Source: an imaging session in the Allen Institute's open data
# A thin sheet of fast cells in one column of mouse visual cortex

When stripes race across a mouse's field of view at 375 degrees per second, most of its primary visual cortex is expected to lose interest. In the column described here, the cells 100 µm below the surface did. But at 200 µm, nearly a third of the responsive neurons fired harder to this stimulus than to any slower one. Another 100 µm down, the same stimulus pushed the population well below its activity on a blank screen.

The fast cells were also the first to respond when a slow pattern appeared. When the pattern vanished, the column paused for a moment, most visibly in its deep layers. Layers only tens of micrometres apart gave quite different reports of the same two seconds of vision.

## The circuit and the experiment

Primary visual cortex receives the eye's signals through the thalamus. In the textbook scheme, thalamic axons end mainly in layer 4 and the bottom of layer 3, with a smaller tier of endings deeper down. Activity then spreads to layers 2/3 and to the output cells of layer 5. Cortex favours slower motion than the thalamus does. In anaesthetised mice its typical cell prefers about three stripes passing per second, or 3 Hz (Frontiers in Neuroscience, 2020, PMC7477338).

This is one hour in one awake, four-month-old male mouse, head-fixed on a running disc with no task. Its neurons, excitatory and inhibitory alike, carried the calcium indicator jGCaMP8s, tethered to ribosomes to keep it in the cell body. A two-photon microscope followed 2,579 cells in eight planes, each 400 µm wide, from 50 to 400 µm deep. Activity is given as the percentage change in fluorescence, ΔF/F.

Layers can only be guessed from the look of the cells. The sparse top plane probably lies at the border of layer 1, and the 100 and 150 µm planes in layer 2/3. The smallest, most crowded cells, at 250 µm, suggest layer 4, which would put 200 µm near the bottom of layer 3. The large cells at 350 and 400 µm suggest layer 5.

The mouse saw drifting stripes, called gratings, for two seconds at a time, with one second of blank grey screen between them. They moved in eight directions. Two blocks varied contrast from 5% to 80% at 1 Hz. Two others varied drift rate from 1 to 15 Hz at 80% contrast. The 1,120 trials included 27 left blank, and six minutes of blank screen divided the session in half.

Much was ordinary. In the drift-rate blocks 1,506 cells (58%) were clearly responsive, meaning that they told the gratings apart and their best grating raised them at least 20% ΔF/F above blank. Three quarters of these preferred 1 to 4 Hz. Their tuning repeated well between the two blocks, with a median correlation of 0.82.

## Fast motion has its own depths

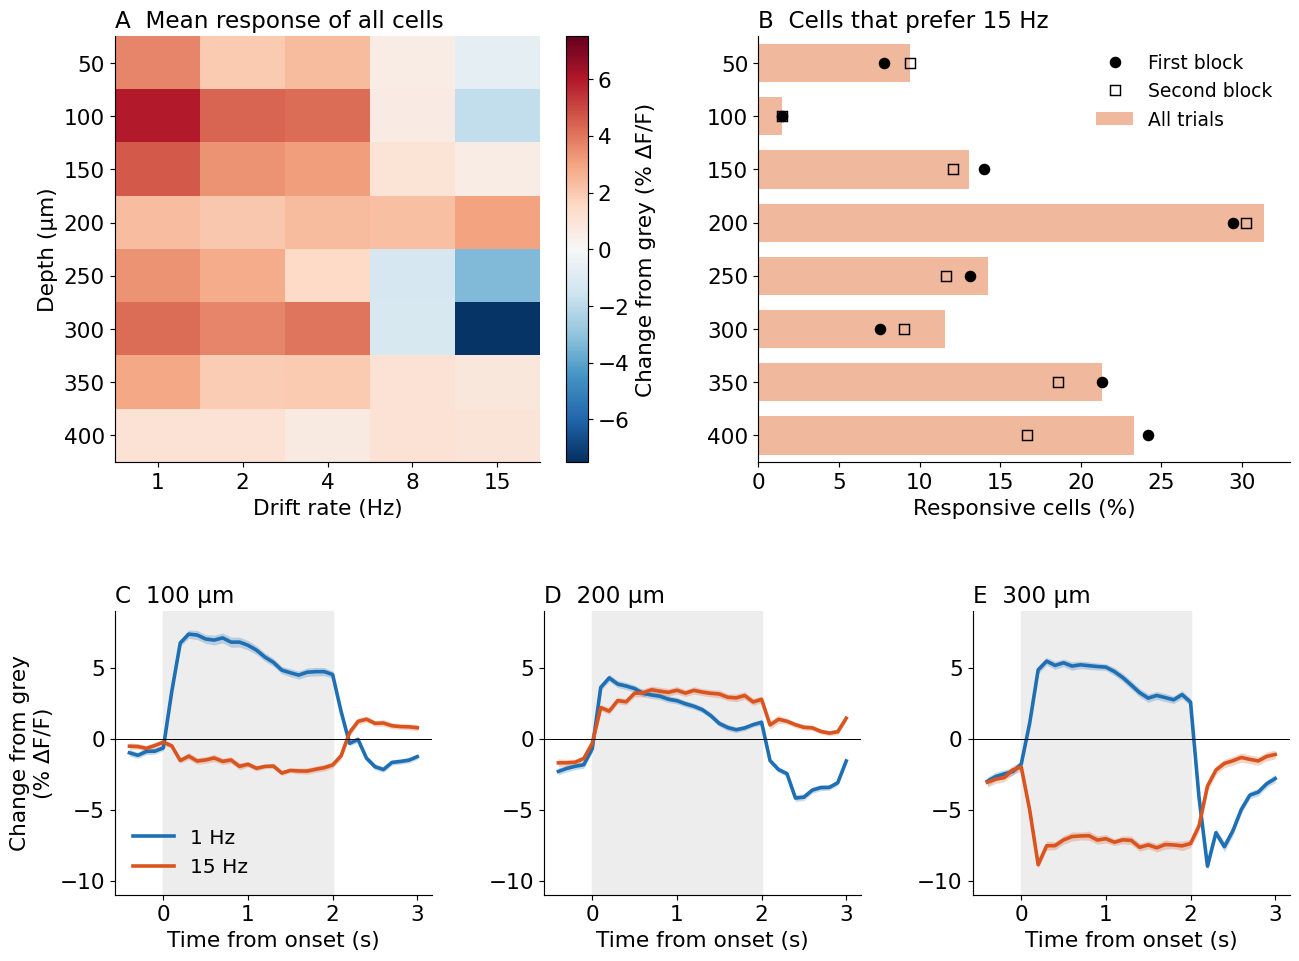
At 200 µm, 81 of 258 responsive cells (31%) preferred 15 Hz, the fastest rate shown (panel B). At 100 µm only 3 of 208 did. The planes directly above and below the sheet held 13% and 14%, so its core is probably less than 100 µm thick. The share fell to 12% at 300 µm, then rose again to 21% and 23% in the two deepest planes, where the fast responses were weaker.

Many of these cells were specialists. In 57% of the fast cells at 200 µm, the response to 1 Hz was less than a quarter of the response to 15 Hz. Their true optimum may lie beyond the range tested.

The sheet was stable. It held 30% fast cells in each of two blocks that began 34 minutes apart, and 28% to 35% in each quarter of the field. It remained among cells of matched noise level, and in raw fluorescence with no correction for surrounding tissue. A calcium indicator can exaggerate a preference for high rates by summing one burst per stripe. That alone would not single out one depth.

A likely explanation is that the fast cells sit where thalamic axons end and inherit the speed of that input. Each further synapse would filter out more of the rapid signal, leaving upper layer 2/3 with almost none. The two peaks resemble the two tiers of thalamic endings, but no connections were measured here.

## The same motion suppresses cells that were already active

At 300 µm, a 1 Hz grating raised mean activity by 4.2% ΔF/F relative to blank, whereas a 15 Hz grating lowered it by 7.4% (panels A and E above). The fast grating suppressed 43% of the cells there and excited 12%. The 250 µm plane was also suppressed, by 3.3%, while the 200 µm plane, imaged at the same instant, rose by 3.0%. Stray light or brain movement would hardly push the two in opposite directions.

At 15 Hz the suppression arrived within about 200 ms and lasted for the whole stimulus. At 8 Hz the 300 µm cells first dropped by 6%, then climbed back to their blank level during the second half of the grating.

This looks like inhibition aimed at one layer, but calcium can reveal suppression only in cells that are already firing. Neurons with high spontaneous activity were suppressed on average at every depth, even inside the fast sheet (by 24% ΔF/F). Such neurons made up 36% of the cells at 300 µm and only 10% at 200 µm. The 300 µm plane stands out largely because it has the most activity to lose. Depth still mattered: active cells lost only about half as much at 350 µm as at 300 µm, and the quieter cells gained 6% at 200 µm but nothing at 300 µm.

One guess is that fast thalamic input recruits inhibitory neurons across the column, and only cells with strong fast excitation of their own overcome it. A loss of steady excitatory drive would look the same in calcium.

## The fast cells respond first

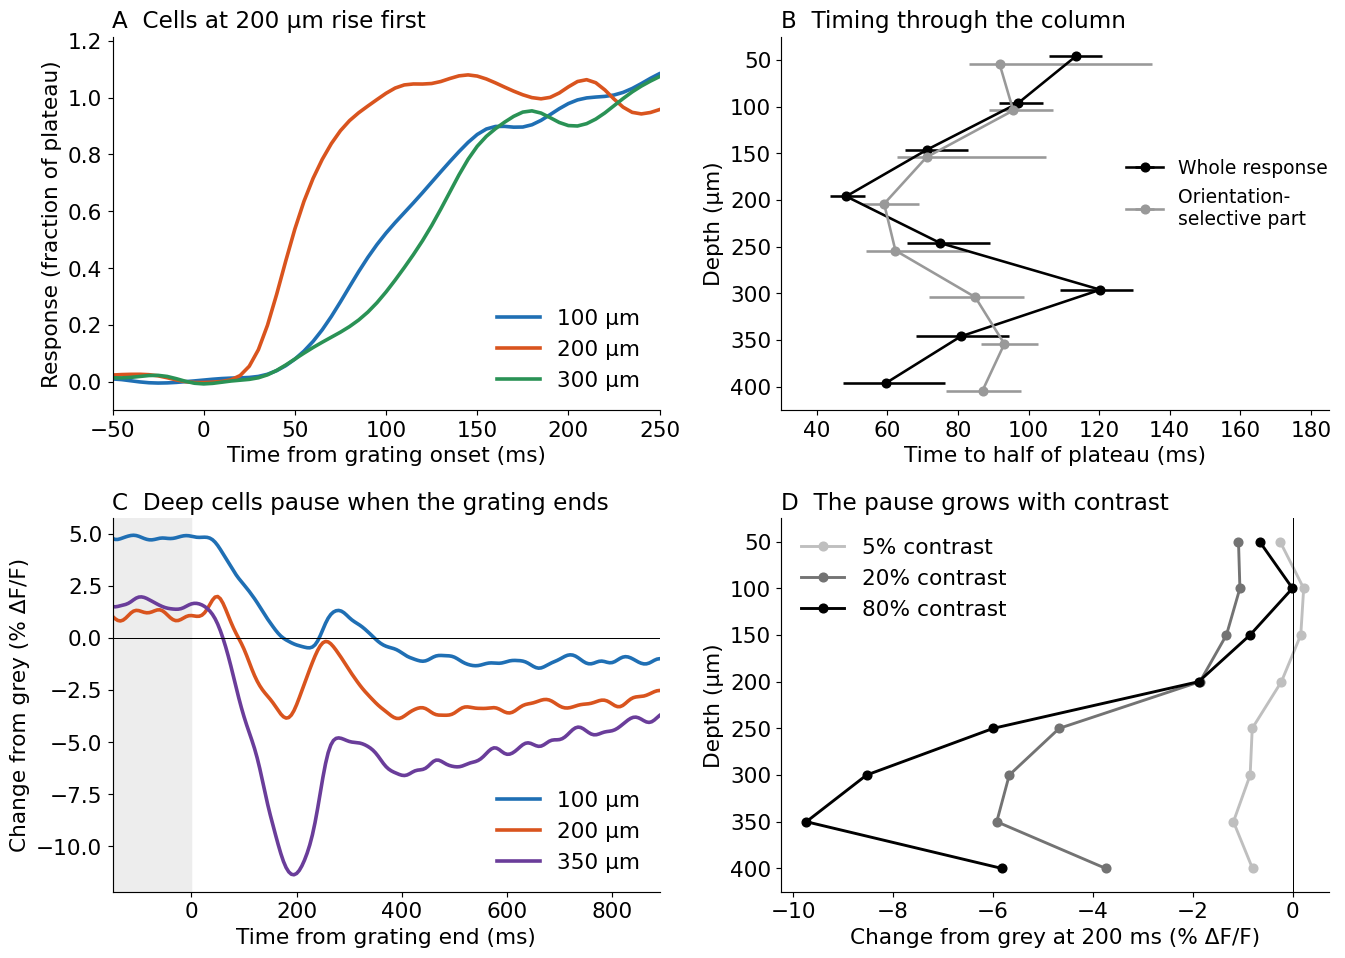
When a slow, high-contrast grating appeared, the 200 µm population reached half of its early plateau in 48 ms (panels A and B). The response came progressively later toward the surface, taking 71 ms at 150 µm, 97 ms at 100 µm and 113 ms at 50 µm. Below the sheet it took 75 ms at 250 µm and 120 ms at 300 µm, then shortened again to 60 ms at 400 µm. These times come from pooling 320 trials. Their differences are more trustworthy than their absolute values, which could be off by about 25 ms.

The fast cells were earliest. Across the column, cells that preferred 15 Hz reached half height in 46 ms, and cells that preferred 1 Hz took 102 ms, for the same slow gratings. Even within the 200 µm plane the two groups took 40 and 106 ms. A sudden onset is itself a rapid change, so cells built for rapid change should catch it first. They were not the sheet's only early cells: without them it still took just 64 ms, against about 90 ms in the planes on either side.

The orientation-selective part of the response, the difference between a cell's best stripes and stripes at right angles, supports only some of this order. It also came first at 200 and 250 µm, at about 60 ms, and reached 100 µm at 96 ms. But it showed no early deep tier, taking 85 to 93 ms at all three lowest depths. The 400 µm plane also looks early partly because suppressed cells lower its plateau, and its excited cells alone took 76 ms. The evidence for direct thalamic drive is therefore stronger for the upper sheet than for the deep one.

## When a grating ends, the deep layers pause

Very few cells signalled the end of a slow grating by firing: only 16, or 0.6%. The dominant response was a pause (panels C and D above). At 350 µm, activity fell to 11% ΔF/F below its blank level, reaching bottom about 195 ms after the stripes disappeared. It rebounded partway at 280 ms, sagged again near 400 ms, and was still 4% low at 900 ms.

The deep population dipped below its blank level on more than 97% of these trials. Spiking inferred from the calcium signal, an estimate that exaggerates sudden drops, fell to about a fifth of its blank rate at 300 to 400 µm. The upper three planes paused too, falling to about two fifths of theirs, but had so little spontaneous activity that their fluorescence barely undershot.

The pause depended on what had just been seen. At 350 µm it was roughly 1%, 6% and 10% ΔF/F deep after gratings of 5%, 20% and 80% contrast. It shrank as drift rate rose and was nearly absent after 15 Hz. After that fastest grating, 107 cells instead jumped above their blank level, as if released from suppression.

Fatigue of individual cells cannot be the whole cause. Cells at 350 µm still dropped by 8% after directions that had left their activity unchanged. An optical artefact is also unlikely, since the top plane hardly dipped while the 400 µm plane, imaged with it, did.

The pause is therefore probably a network event. Excitation may be withdrawn while inhibition lingers, or the input from retina and thalamus may itself dip. The sharp first trough and the shallow second one lie about 200 ms apart. That resembles the rhythm near 5 Hz that visual stimuli can evoke in mouse cortex, whose origin in the thalamus or the cortex is disputed (Communications Biology, 2026, PMC12894671). The end of a grating may set off one or two damped cycles of that rhythm.

## A few dozen cells carry the direction of motion

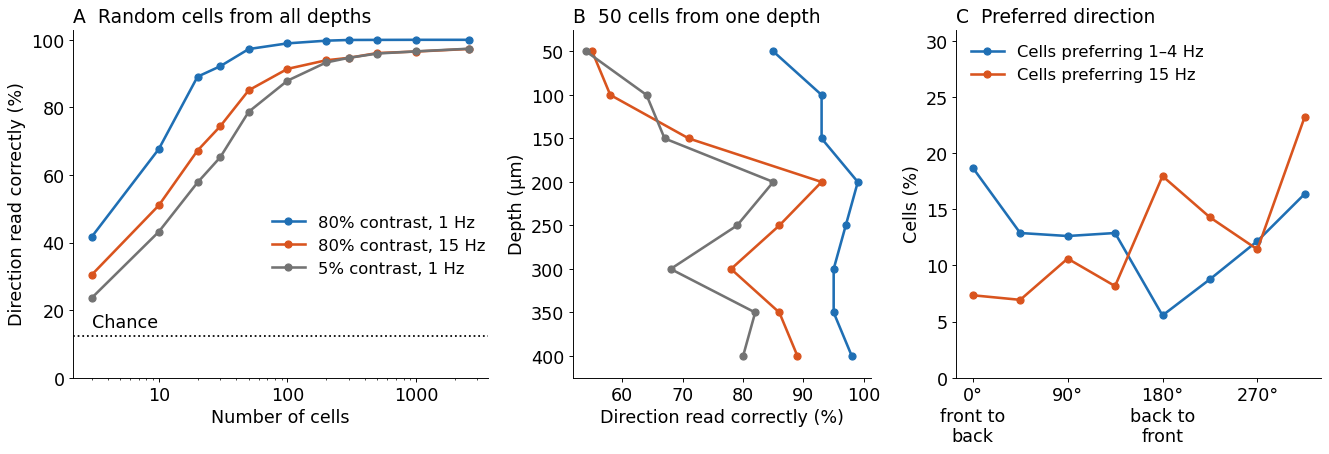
About 23 randomly chosen cells were enough to identify which of eight directions a strong, slow grating had moved in, on 90% of held-out trials (panel A). The same accuracy took about 85 cells at 15 Hz and about 130 at 5% contrast. The whole population scored 97% or better in all three cases. With the trial labels shuffled it scored 11% to 14%, which is chance.

Faint gratings used much the same code as strong ones. A readout of the whole population trained only at 80% contrast was 93% correct at 5%. Contrast changed how many cells were needed far more than it changed what each cell meant.

The fast sheet was the best source, with the deepest planes close behind (panel B). Fifty cells from 200 µm gave 93% accuracy at 15 Hz, against 58% for fifty cells from 100 µm. They were also better at 5% contrast, 85% against 64%. The superficial cells did not simply miss faint gratings. Their mean response was at least as large as the sheet's, 3.2% against 2.5% ΔF/F, but it said less about direction.

Fast cells were as selective for the orientation of the stripes as slow cells, but cared less which way the stripes moved. Only 25% responded at least three times more to their best direction than to its opposite, compared with 58% of cells preferring 1 to 4 Hz. Cells that responded at both 1 and 15 Hz also lost direction selectivity at the higher rate, where the screen could draw each cycle in only four steps. This fits a mechanism that compares inputs across a fixed delay, which works only over a limited range of speeds.

Assuming the institute's usual screen layout, slow cells favoured front-to-back motion, the way the world flows past a running mouse: 209 preferred it and 62 preferred the reverse (panel C). Earlier work found such a bias in layer 2/3 pyramidal cells only at low contrast (eLife, 2020, PMC7591255). Here it was present at 80% contrast too. The fast cells lacked it. They appear to lean the other way, but that reversal was clear in only one of the two blocks.

## One hundred cells prefer an empty screen

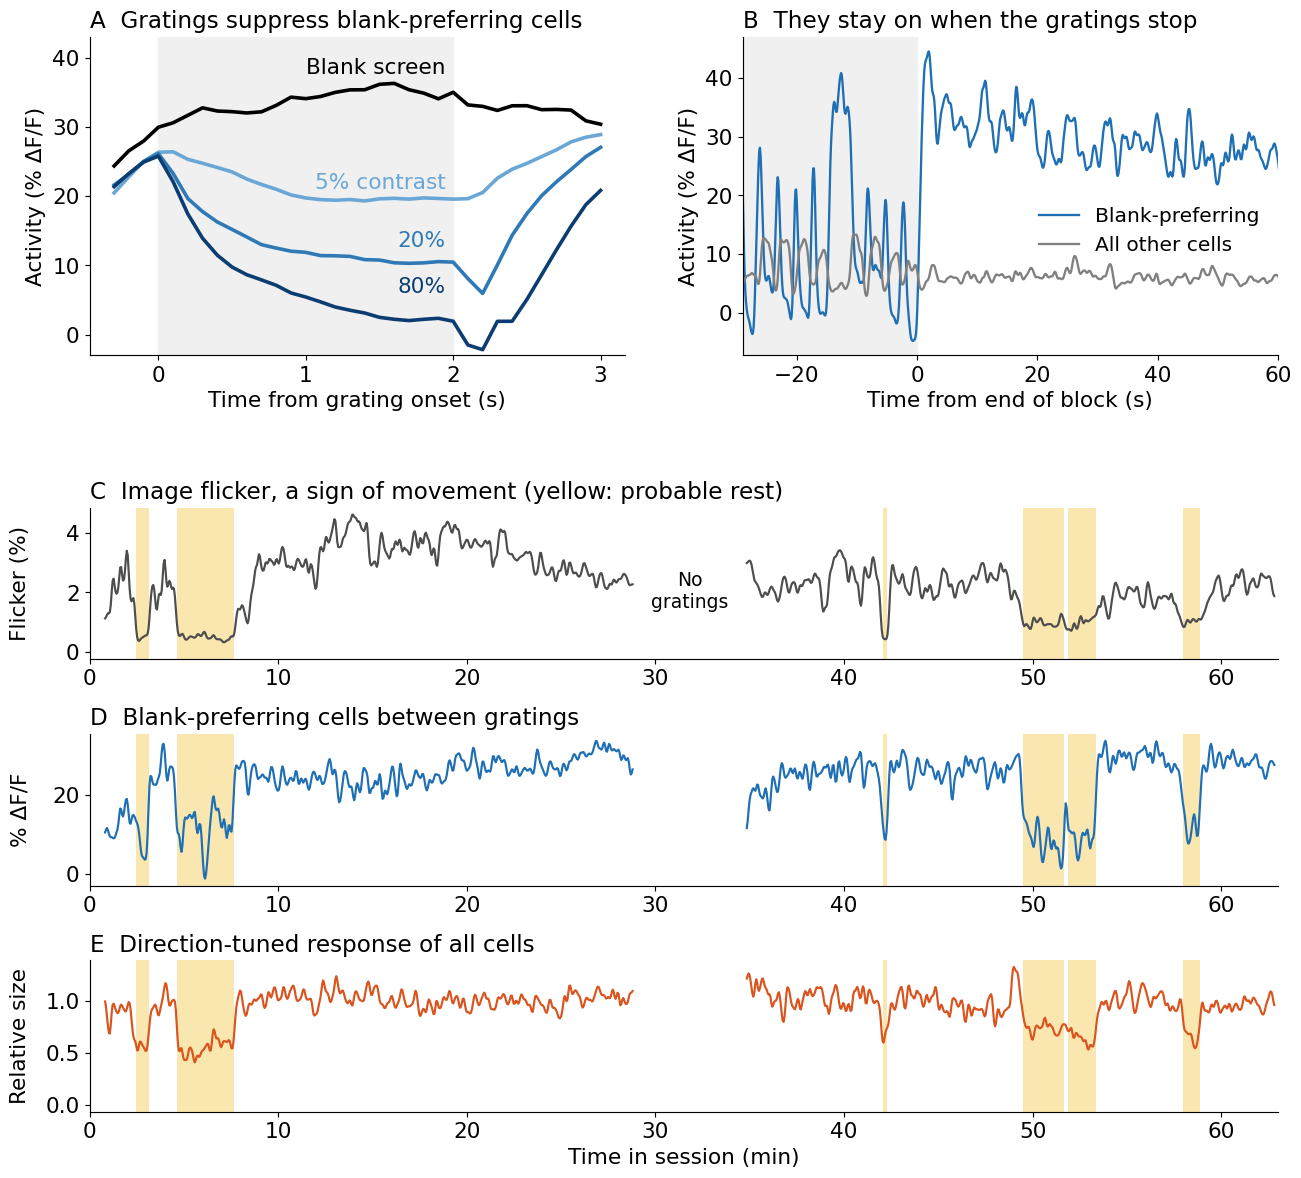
One hundred neurons (3.9%) were active on a blank screen and suppressed by strong gratings of every direction. They made up 6.2% of cells at 300 to 400 µm and 1.5% of those in the top three planes. The property was dependable: of cells picked out as suppressed in one half of the session, at least 97% were suppressed in the other half.

These cells were remarkably sensitive (panel A). From a blank level of 34% ΔF/F, a grating of only 5% contrast took away 14 points, half as much as an 80% grating did. Their raw fluorescence fell while the tissue around them brightened slightly, so the suppression was their own.

They recovered during each one-second gap, which could pass for anticipation of the next grating. The long break argues against that. When the gratings stopped, the cells switched on and stayed on (panel B), averaging 34% over the first 20 seconds and still 24% in the sixth minute. During the break they produced 15% of all inferred spiking in the column.

In upper layers, inhibitory neurons that express the peptide VIP are known to be suppressed by high contrast (PMC7591255). The cells here were mostly deep, and their type is unknown. They could inherit their behaviour from retinal and thalamic cells that are suppressed by contrast, or be held down by local inhibitory cells that pool all orientations.

## Five quiet spells turned the column down

No record of running or of the eyes was available, but the images carry a clue. For most of the hour their background brightness flickered rhythmically, as it might with a mouse's stride. Five times the flicker subsided and the background brightened by 5% to 8%. These spells, one of them briefly interrupted, lasted between 18 seconds and four minutes and covered 16% of trials (panel C above). The likeliest reading is that this mouse ran most of the time and these spells were rests.

In every spell the direction-tuned response of the population shrank, to between 55% and 69% of its size in neighbouring trials (panel E). The blank-preferring cells were hit harder, dropping from 26% to 10% ΔF/F between gratings (panel D). Their message may be closer to "moving, with nothing in view" than to "nothing in view".

Total inferred spiking changed inconsistently, ranging from 81% to 117% of neighbouring levels. What the column reliably lost was stimulus-specific activity, at every drift rate and contrast. Slow and fast motion suffered about equally, although the trials are few. Twenty-five cells at 1 Hz, or one hundred at 15 Hz, normally read direction on 95% of trials. At rest both fell to about 72%, on 21 and 14 trials respectively.

Running and arousal are known to raise the gain of mouse visual cortex, probably through neuromodulators and the release of inhibition. These spells fit that picture, though partly closed eyelids could contribute. A shift in focus is unlikely to be the whole cause, since even the cells that brightened most at rest lost 30% of their tuned response. The spells did not create the layered pattern. The fast sheet was unchanged with them left out, and the deep pause occurred in both states.

## What one session can show

This is one column in one mouse, tested with one stripe width, and its cell types are unidentified. The mean response to an identical grating halved over the hour while the focus drifted by up to 9 µm, so adaptation cannot be separated from optical change. The comparisons between drift rates and contrasts rest on interleaved trials and are largely protected from that decline.

The firmest results are the concentration of fast, early cells at 200 µm, the suppression of spontaneously active cells by fast motion, and the deep pause after a grating ends. The thalamic explanation is a hypothesis with a clear test: the fast cells should receive more direct thalamic input than their slow neighbours in the same plane.

